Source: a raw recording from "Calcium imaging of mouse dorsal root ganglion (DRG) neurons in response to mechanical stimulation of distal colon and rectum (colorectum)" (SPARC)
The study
The authors keep DRGs (T12 to S1) connected to the colorectum ex vivo in 32–34°C Krebs solution, stimulate the colorectum by distension, mucosal shear and chemicals, and image neurons across whole ganglia to map which respond.

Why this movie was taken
It is one of many recordings made to survey responses by ganglion and stimulus; it was not chosen for its content. It shows the S1 DRG of a 16-week female (zymosan group; the record does not explain this). VGLUT2 neurons express GCaMP6f (brighter when calcium rises); widefield. The stimulus, read from the file name, is fluid flow along the colorectal lining (protocol 20–30 ml/min); its onset is not recorded. Top: fluorescence as deposited, reduced in size. Bottom: same field, aligned, showing local rise over baseline relative to surroundings (black none, white 4%), lightly smoothed; whole-field changes are hidden, and movement, focus shifts or debris can light it up. 175 frames, one in 12 of 2100, over about 35 s (timed from this mouse's other recordings); brief events can be missed. Scale not recorded. Only a small share of the neurons serve the colon.

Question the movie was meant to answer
Does fluorescence change in any neurons of this ganglion during the mucosal shear recording, and if so where and when?

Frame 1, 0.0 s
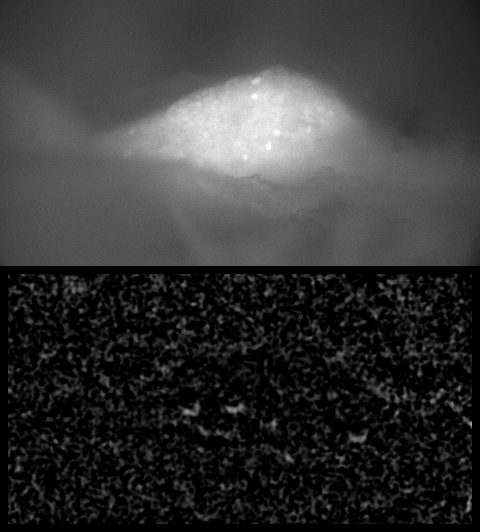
The S1 dorsal root ganglion holds the cell bodies of sensory neurons, each with one axon branch running to peripheral tissue and another toward the spinal cord. In colorectal afferents, stretch or shear at the endings opens mechanically gated channels. If the depolarisation triggers spikes, these travel up the axon and can invade the soma, where voltage-gated calcium channels open and GCaMP6f brightens. Flow along the lining tests which somata receive such input. Only a small share serve the colon, so even an effective stimulus should recruit scattered cells rather than the whole ganglion.

At this point the ganglion gives no clear sign of a response. Its packed, rounded somata glow within a spindle that tapers into nerve or root. A few stand out, but one frame cannot separate high resting calcium from strong expression, poor health or position near the focal plane. Much of the diffuse glow probably comes from out-of-focus neurons beneath.

The local-rise map is mostly noise, with a few faint crescents in the lower ganglion and one in the tissue beside its margin. Their curved outlines, and one lying off the ganglion, suit slight tissue movement better than whole-soma calcium rises. Whether flow has begun is unknown.

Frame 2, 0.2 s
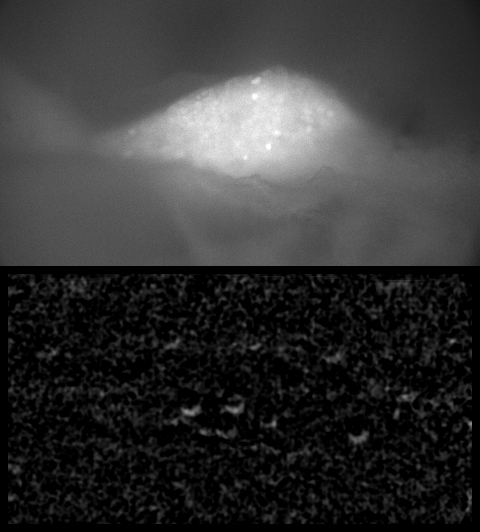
No neuron in the ganglion shows a convincing calcium rise over this fifth of a second. GCaMP6f typically brightens within tens of milliseconds of a spike burst and fades over hundreds, so a soma strongly invaded by spikes now should light up as a filled disc, and none does. The brightest somata keep their places and look about as bright, so their glow still cannot be read as activity.

The faint crescents in the lower ganglion and in the tissue beside it persist, and most curve the same way. A shared orientation inside and outside the ganglion strengthens the case for slight displacement or focus change relative to the baseline, since separate neurons would not all brighten along the same rim. Weak patches near the upper margin are no stronger than the flicker. The ganglion is therefore either not yet receiving shear-driven spikes, or receiving too few to detect.

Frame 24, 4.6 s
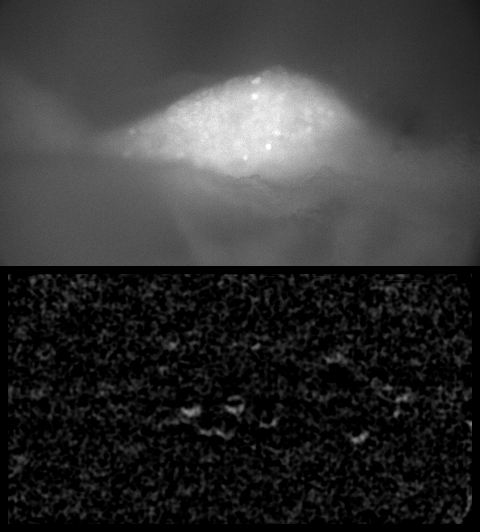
The ganglion stays quiet through these four and a half seconds: no soma brightens as a whole cell, and the brightest neurons hold the same glow they began with. Steady brightness with no rise or decay suits strong expression or a raised resting calcium better than shear-evoked firing.

The crescents in the lower ganglion and the one in the tissue beside it neither grow nor fade. A brief burst would have decayed within about a second, and sustained firing should fill a soma rather than one rim. The same marks sit at the same sites in a distension recording of this ganglion, so they are probably rims of specks in the optics, exposed because the tissue sits away from its baseline position.

Mucosal afferents are usually silent at rest and fire a brief burst when the lining is deformed (PMC6288476), so the start of flow matters most. In distension recordings of this ganglion the tissue jumps whenever the colorectum appears to be loaded. It has not moved here, so flow has probably not begun and this is most likely the resting state.

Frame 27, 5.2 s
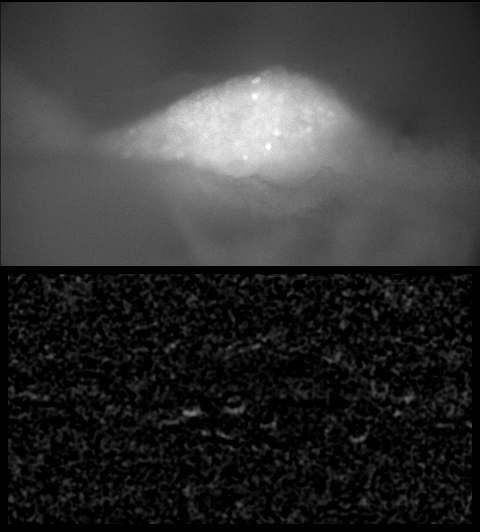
Flow along the lining has probably just begun, because the ganglion starts to move. A thin dark border newly edges the fluorescence image at 5.2 s, where the frame was shifted to follow the tissue. In a distension recording of this ganglion the tissue shifts in four blocks of about 5 s, matching the published 5 s pressure steps (PMC6513768), and in its other shear recording it shifts at 5.4 s. Loading the colorectum therefore seems to tug the ganglion through its nerve, or to disturb the bath. The onset is inferred from that movement, not recorded.

No neuron fires detectably yet: no soma brightens as a filled disc, and the brightest cells keep their glow. The crescents in the lower ganglion weaken together with the one in the tissue beside it, while a faint streak appears along the upper margin. Separate neurons clearing calcium would not dim in step with a mark outside the ganglion, so a shared displacement explains this better.

If flow has started, any shear-sensitive mucosal afferents should recruit their somata soon.

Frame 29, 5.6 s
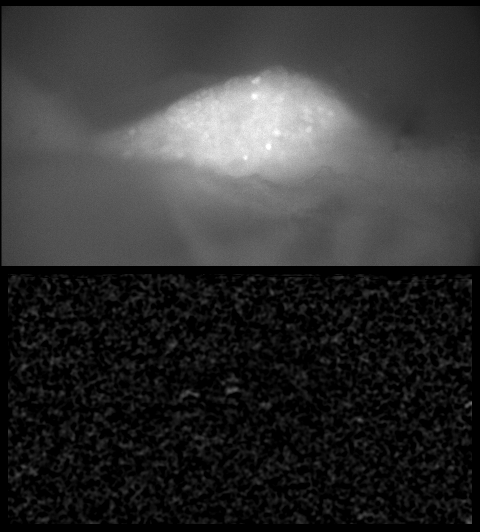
The ganglion is being carried to a new position, probably by the start of flow, and still no neuron gives a convincing calcium rise. The blank border along one edge of the fluorescence image widens steadily from 5.2 to 5.6 s, to about 2% of the field height, while the somata stay put, as expected if the deposited frames were shifted to follow drifting tissue. The fold beside the lower margin softens while some somata look crisper, so the tissue is probably also moving through focus.

The crescents nearly vanish by 5.4 s. At 5.6 s two weak marks return in the lower ganglion, now arched the opposite way, and the mark beside the margin shrinks to a speck. Calcium within a soma has no reason to swap rims in 0.2 s. A speck fixed in the optics would do this, because motion correction moves it across the tissue and exposes its other rim, inside and outside the ganglion alike.

Continued drift suits a sustained load on the colorectum better than a single jolt.

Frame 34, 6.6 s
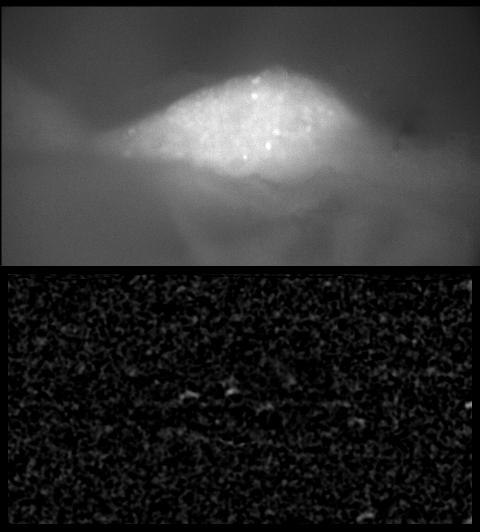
As flow probably takes hold, one small region of the ganglion changes, though not in a way that proves firing. A faint soma-sized patch brightens by about 0.5–1% between 5.8 and 6.6 s in the half away from the tapering end, while the spot beside it, nearer the upper margin, dims by about 1%. A brief burst from a shear-sensitive neuron could brighten one cell, but the paired dimming suggests a blurred structure shifting sideways. The same bright site reappears as flow seems to begin in this ganglion's other shear recording.

The two arched marks at mid-ganglion strengthen over the same second, with marks in the surrounding tissue and a streak along the lower margin. Neuronal calcium cannot explain these together; specks in the optics and tissue edges crossing a displaced field can. The fold beneath the ganglion and many somata look softer by 6.6 s, so depth is changing too.

The blank border has stopped widening steadily, so the ganglion has reached its new mean position.

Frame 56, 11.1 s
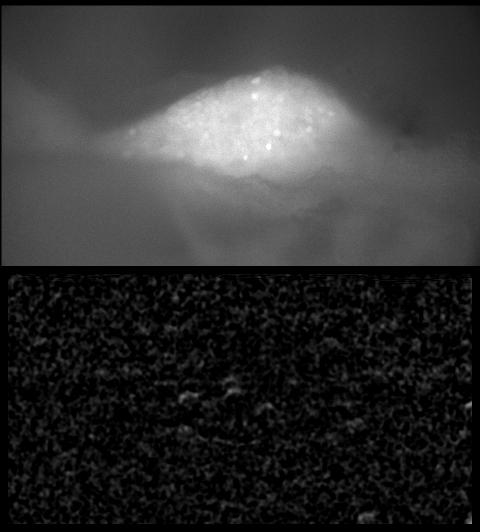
The ganglion now holds its displaced mean position but begins to rock about it, and no neuron shows a clear calcium response. From about 7.2 s the blank border widens and narrows between successive frames, which it did not do before 5 s. Pulses in the flow could shake the colorectum and nerve this way, though the pump itself is not seen.

The faint soma-sized patch in the half away from the tapering end fades into noise by about 8 s. A short onset burst could fade like this, as mucosal afferents elsewhere fire briefly (PMC6288476), but so could tissue settling after a tug.

The two arched marks at mid-ganglion stay as thin arcs to 11.1 s, as does the mark in the tissue well below. Their persistence suits specks viewed against displaced tissue; tonic firing should fill somata. The fold beneath the ganglion looks sharper at 11.1 s while the arcs remain, so focus alone does not explain them. A faint patch near the lower margin at 11.1 s is too weak to count.

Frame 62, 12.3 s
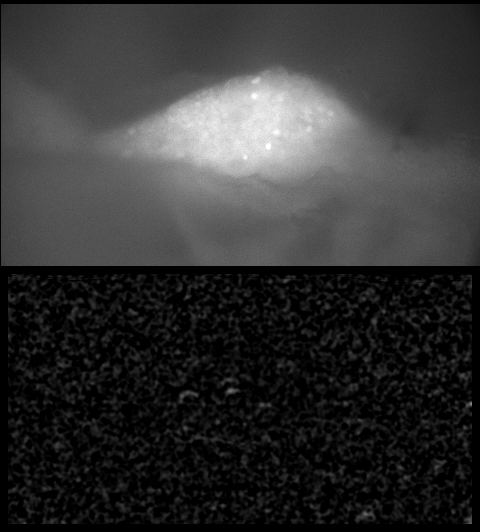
No neuron begins a clear calcium rise in this interval, and the ganglion keeps rocking. The blank border roughly doubles and halves from one frame to the next, and 12.3 s falls at a narrow phase. The two mid-ganglion arcs thin there, the weaker mark beside them fades and the streak along the lower margin is nearly gone. This is the ganglion passing closest to its resting position within a cycle, not a lasting relaxation. The brightest somata hold their glow and position.

The patch near the lower margin lingers to about 11.5 s before sinking into the flicker. That fading time would suit GCaMP6f decay after a small burst, but the patch is diffuse, barely above noise and beside the streak, so edge movement is at least as likely. Sustained shear-driven firing still has no convincing support, though weak or out-of-focus responses could be missed.

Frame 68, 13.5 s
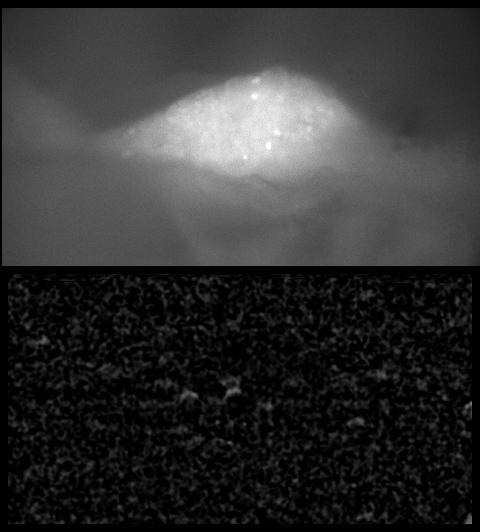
The ganglion goes on rocking about its displaced position, and no neuron yet shows a convincing calcium rise. The blank border widens and narrows several times, ending on a wide phase at 13.5 s while the somata hold their corrected positions. The fold beneath the ganglion softens at that phase, so depth changes along with sideways position. Repeated cycles suit a pulsing load better than a slow drift.

The mid-ganglion marks change shape as this happens: one arc becomes a blunt wedge, while its neighbour gains a second limb from about 12.9 s and thickens. Building calcium could thicken a signal, but it should fill a rounded soma, and these remain partial outlines. Patches also emerge in tissue beyond the ganglion's tapering end and beside its opposite lower flank, while the mark well below it fades. Changes outside the neurons in step with those inside suit specks in the optics seen against a different tissue position, so the two-limbed mark is not evidence of firing.

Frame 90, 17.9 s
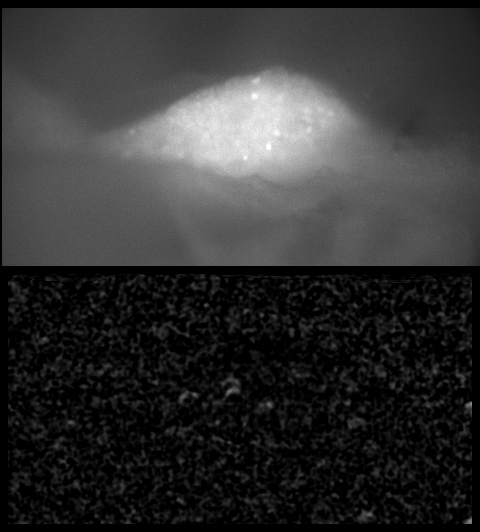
No neuron in the ganglion shows a clear burst-like rise while the tissue keeps rocking. The blank border swings between narrow and wide phases throughout, with no overall drift, so the load on the colorectum has probably become steady apart from its pulses.

The two mid-ganglion marks follow that position. The blunt wedge reopens into a thin hooked arc, then looks broken by 17.9 s; its two-limbed neighbour is clearest at 17.9 s, a wide phase, as stacked curves rather than a filled cell. GCaMP6f is largely kept out of the nucleus, so a somatic rise can look like a ring, and shape alone cannot rule out firing. But both marks recur at these sites in a distension recording of this ganglion and take opposite rims at opposite positions, as specks in the optics would. The mark well below the ganglion returns by 14.3 s, outside any packed somata.

A faint patch near two of the brightest somata is a little stronger at 17.9 s; another speck crossing bright tissue could produce it.

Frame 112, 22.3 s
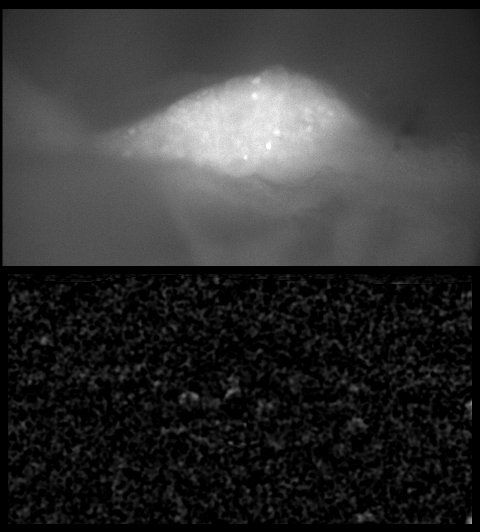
The ganglion still shows no burst-like calcium response as the tissue rocks on. The mid-ganglion mark nearer the tapering end holds as a hooked arc to about 20.1 s, and by 22.3 s is a small, partly filled patch. Slow calcium accumulation during tonic firing could fill a soma, but the fill is clear in only one frame, when the blank border is near its widest, so position explains it better. Its neighbour stays partial, the upper limb weaker than the lower.

These arcs avoid the brightest somata, where a simple misalignment of bright cells should be strongest. That fits round specks in the optics, which lie wherever they happen to fall over the ganglion.

The patch beside the brightest somata persists weakly and spreads out rather than growing, and marks outside the ganglion continue. No neuron shows the rapid 3% rise that the group uses as its criterion for a response (PMC6513768); a smaller one could be lost in this movement.

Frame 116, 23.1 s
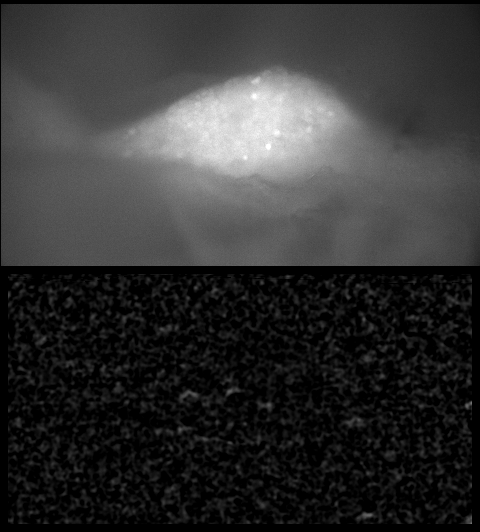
No neuron sustains a calcium rise here. The mid-ganglion mark that looked like a partly filled soma at 22.3 s is a thin hooked arc again by 22.5–22.7 s and stays so to 23.1 s. Tonic firing should have kept it filled. A brief transient could have faded this fast, but the fill went as the blank border narrowed, so displacement is likelier. The border widens again by 22.9 s and narrows by 23.1 s, so the ganglion is still rocking; pulsing flow could drive this, but that is a guess.

The patch beside the brightest soma gathers into an arch at 22.7–22.9 s, then weakens. A similar arch forms in tissue outside the ganglion, and the lower-margin streak returns. The two arches share a curve although one lies off the neurons, as specks in the optics would; the streak instead needs a tissue edge shifting or slightly misaligned. The neighbouring mid-ganglion arc persists unchanged in kind, so it adds nothing in favour of firing.

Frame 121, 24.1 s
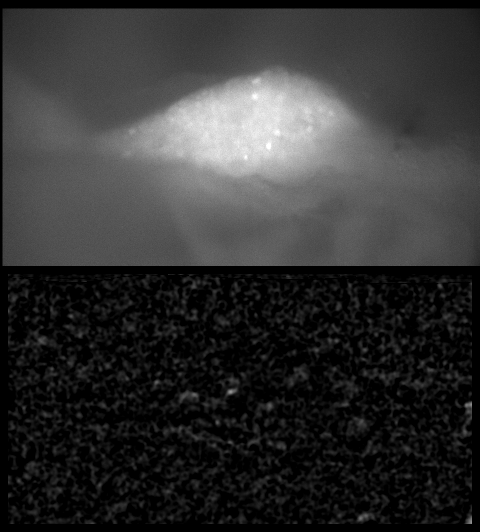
No neuron shows a convincing calcium response; the ganglion's rocking now looks regular. The blank border widens in steps to 23.5 s, drops back at 23.7 s, then widens again to 24.1 s. With the wide phases near 22.3 and 22.9 s, this gives an apparent cycle of about 0.6 s. Earlier, at 7–12 s, wide and narrow frames nearly alternated, so the sampling is too coarse to fix the true rhythm. The rocking was absent before the ganglion was displaced, so it probably comes with the flow; a pulsing pump is a likely source but is not seen.

The mid-ganglion marks change partly in step: the neighbour splits into two limbs at both wide phases, while the mark nearer the tapering end thickens again at 24.1 s, as it did at 22.3 s. Shape recurring with position favours movement over spikes. The fold beneath the ganglion also softens, so depth is probably changing too. The faint patch off the ganglion's lower flank fades at 23.7 s and returns, while the patch near the bright soma stays weak.

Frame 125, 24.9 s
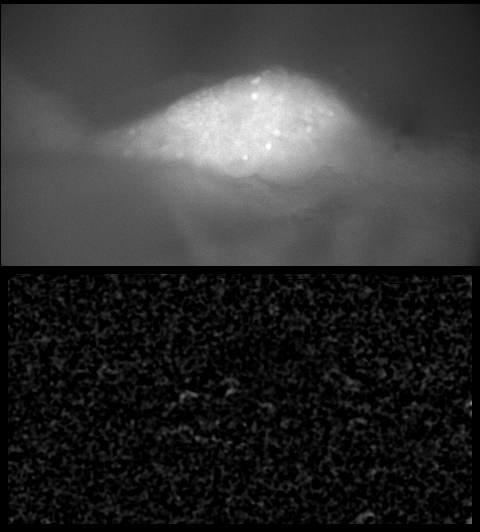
No neuron fires detectably here; the ganglion completes another movement cycle. The blank border narrows from 24.1 to 24.3 s, widens again by 24.7 s and narrows by 24.9 s, continuing the roughly 0.6 s spacing of wide phases since 22.3 s. In an ex vivo preparation, heartbeat and breathing cannot drive this, and colonic contractions are usually much slower. The movement was absent in the first five seconds, so a constantly running bath or stage vibration is less likely than pulses in the luminal flow.

The mid-ganglion mark nearer the tapering end follows the cycle: thick at 24.1 s, thin at 24.3 s, fuller at 24.7 s and hooked again at 24.9 s. The patch off the lower flank also vanishes and partly returns as an arch by 24.7 s, although it lies outside the ganglion. Somatic calcium could be paced by pulsatile flow, but that would not explain the outside patch.

The neighbour still shows two limbs at 24.9 s, so its splitting is less tied to wide phases than I suggested. It remains an outline, not a filled cell.

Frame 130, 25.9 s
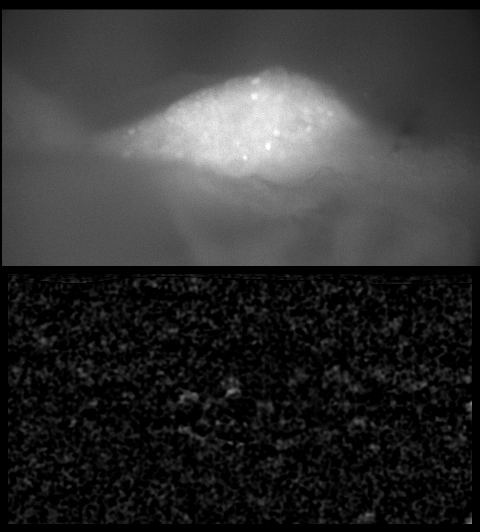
No neuron shows a separate calcium rise; the ganglion goes through two more movement cycles. The blank border widens to 25.3 s, snaps back by 25.5 s and widens again to 25.9 s, keeping the 0.6 s spacing. With only three frames per cycle, the true rhythm could still be faster.

The mid-ganglion marks thin at 25.5 s and thicken by 25.9 s, so the fuller shapes again belong to a position rather than a firing episode. Off the lower flank, a patch rounds into a small ring by 25.3 s, breaks up at 25.5 s and partly returns. A ring could be nucleus-excluded GCaMP6f, but this one lies outside the packed somata and tracks the movement.

Dust fixed in the optics would shift against motion-corrected tissue, leaving such rings and arcs inside and outside the ganglion and away from bright somata. This ring strengthens that reading for all of them, and leaves the arcs no value as evidence of firing.

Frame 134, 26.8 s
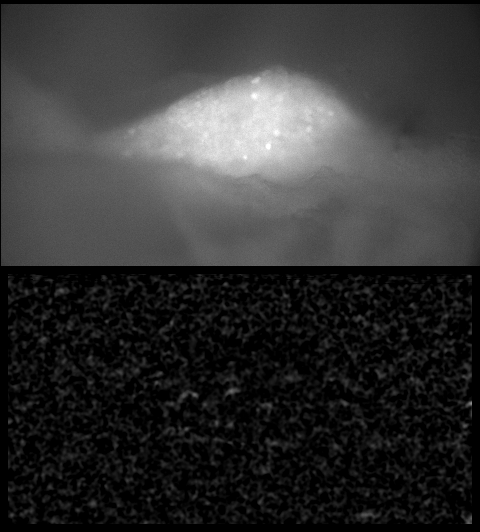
No neuron in the ganglion shows a separate calcium rise, and the tissue goes through another movement cycle. The blank border narrows at 26.1 s, is wide again at 26.6 s and narrow at 26.8 s, keeping the roughly 0.6 s spacing. The mid-ganglion mark nearer the tapering end is a wedge at both wide phases and a thin arc by 26.8 s, so its fill again returns with position.

By 26.8 s the neighbour has lost its upper limb, while the lower-margin streak and the patch off the ganglion's flank nearly vanish, and the fold beneath looks crisper. Neurons ceasing to fire would not clear marks outside the ganglion, so a shared return towards baseline position or focus fits better. However, the streak and patch were still present at the similarly narrow 26.1 s, so sideways position alone does not set them; depth probably contributes. The two residual arcs persist as thin rims, as specks in the optics should while the ganglion stays displaced.

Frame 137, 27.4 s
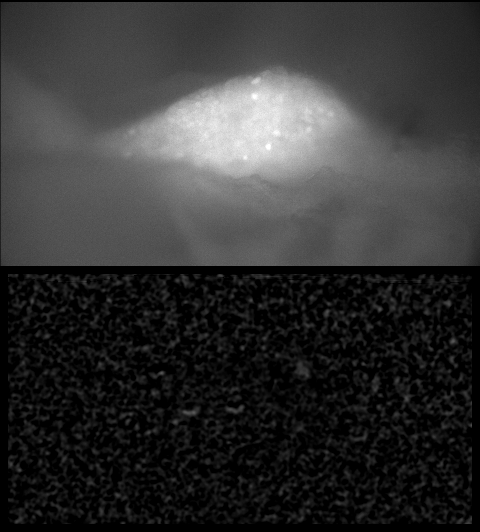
Flow has probably just stopped, and a small soma-sized region brightens as the ganglion swings back. The blank border collapses after 27.2 s, ending a displacement of about 22 s; in this ganglion's other shear recording the tissue also returns at about 27.5 s. The end of flow is inferred from this movement, not recorded.

A filled, rounded patch appears at 27.2 s in the half of the ganglion away from the tapering end, deep to the upper margin, and stays in place at 27.4 s. It is soft-edged and broader than the brightest somata, so it could be a larger or slightly out-of-focus cell. An onset within 0.2 s suits GCaMP6f after a spike burst, and an afferent can respond to the release of a stimulus. But this spot dimmed as the displacement began, so tissue shifting there could also brighten it now.

Both mid-ganglion arcs jump together to a lower position and reverse their curve, as specks in the optics should, and the lower-margin streak vanishes. The patch does not jump with them, so it is not a speck.

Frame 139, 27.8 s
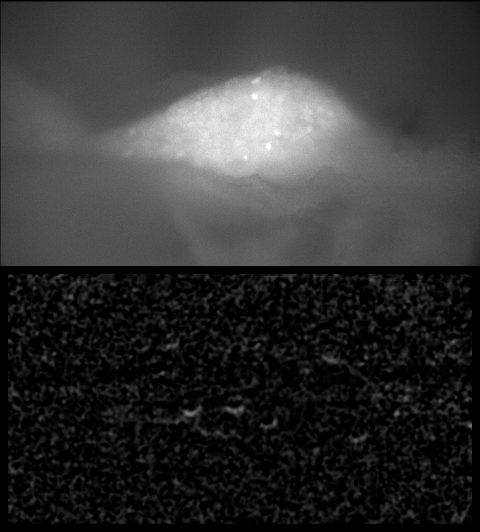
The soma-sized patch weakens as the ganglion comes to rest. In the half away from the tapering end, it is broken at 27.6 s and by 27.8 s has fallen to near the flicker. A fade over a few tenths of a second suits GCaMP6f after a few spikes, but it follows directly on the tissue's return, so a brief calcium transient remains possible rather than shown. Sustained firing is not supported.

The blank border is narrow and constant from 27.6 s, so the rocking has ended too. Displacement and rocking stopping together support a single cause, most likely the luminal flow.

As the patch fades, the mid-ganglion arcs strengthen as cups, and similar cups appear near the lower rim of the brightest soma and in tissue off the lower flank. Shared curvature inside and outside the ganglion again points to specks in the optics, now showing the rims they showed before flow, not to several neurons firing together. The streak along the nearby upper margin needs tissue displacement or imperfect alignment.

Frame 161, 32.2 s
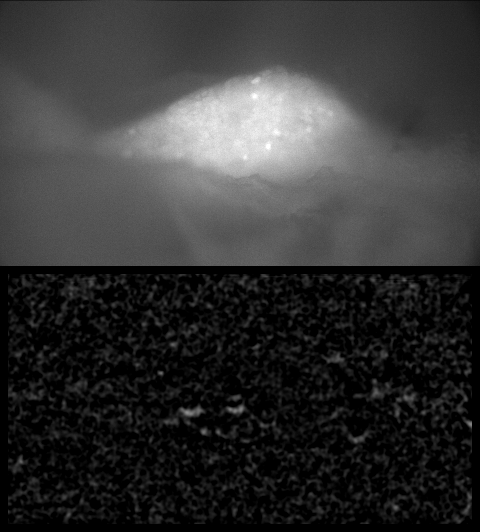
The same small region brightens a second time, more strongly, after the ganglion has come to rest. Deep to the upper margin, in the half away from the tapering end, a filled patch rises from 28.0 s, peaks at 28.2–28.6 s about 1% above its later level, and is gone by about 29.2 s. Fast rise and slower fade suit GCaMP6f after a few spikes, and the blank border stays constant throughout, so gross movement does not explain it. An off-response, perhaps to the colon rebounding after flow, is plausible.

Other recordings of this ganglion cut both ways. The same spot brightens after this flow's repeat and after most distension steps are released, as a colorectal neuron might. But its neighbour dims slightly each time, as here, and the pair reverses when loading begins. Calcium entry cannot lower a neighbour's fluorescence, so local tissue settling after each release may explain part or all of it. The rise is also below the group's 3% criterion (PMC6513768).

The mid-ganglion arcs, the upper-margin spot and the cup off the lower flank persist to 32.2 s without transients.

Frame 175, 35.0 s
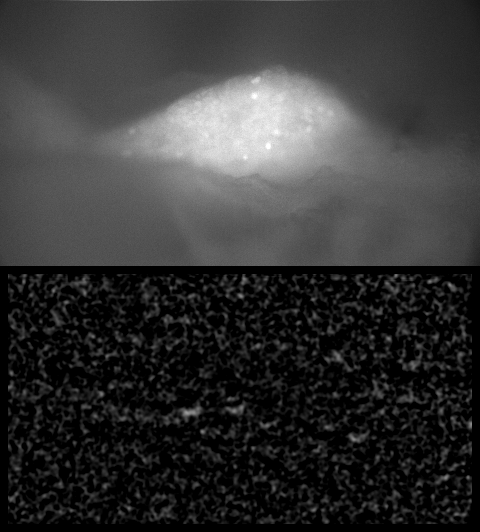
The ganglion ends the recording at rest without a clear shear-evoked response. The candidate spot deep to the upper margin does not brighten detectably again, so activity there, if real, was confined to the seconds just after the flow probably stopped.

The spot on the upper margin strengthens around 33.6 s and then weakens, but it straddles the tissue edge rather than filling a soma. The mid-ganglion arcs and the cup off the lower flank keep their places throughout, as specks against still tissue should. Patches beyond the ganglion recur at similar sites. The somata and the fold are both marginally softer than after flow ended, suggesting slow settling in depth. The coarser flicker at 35.0 s also marks the first frame, so it comes from less time-smoothing at the ends of the record and is not activity.

In mice, S1 held only 8.3% of the colorectal afferents found in L5–S1, and about one in five of those were mucosal, shear-sensitive cells (PMC6513768). Few may lie in focus here, and weak or brief responses could be missed, so this quiet does not prove insensitivity.

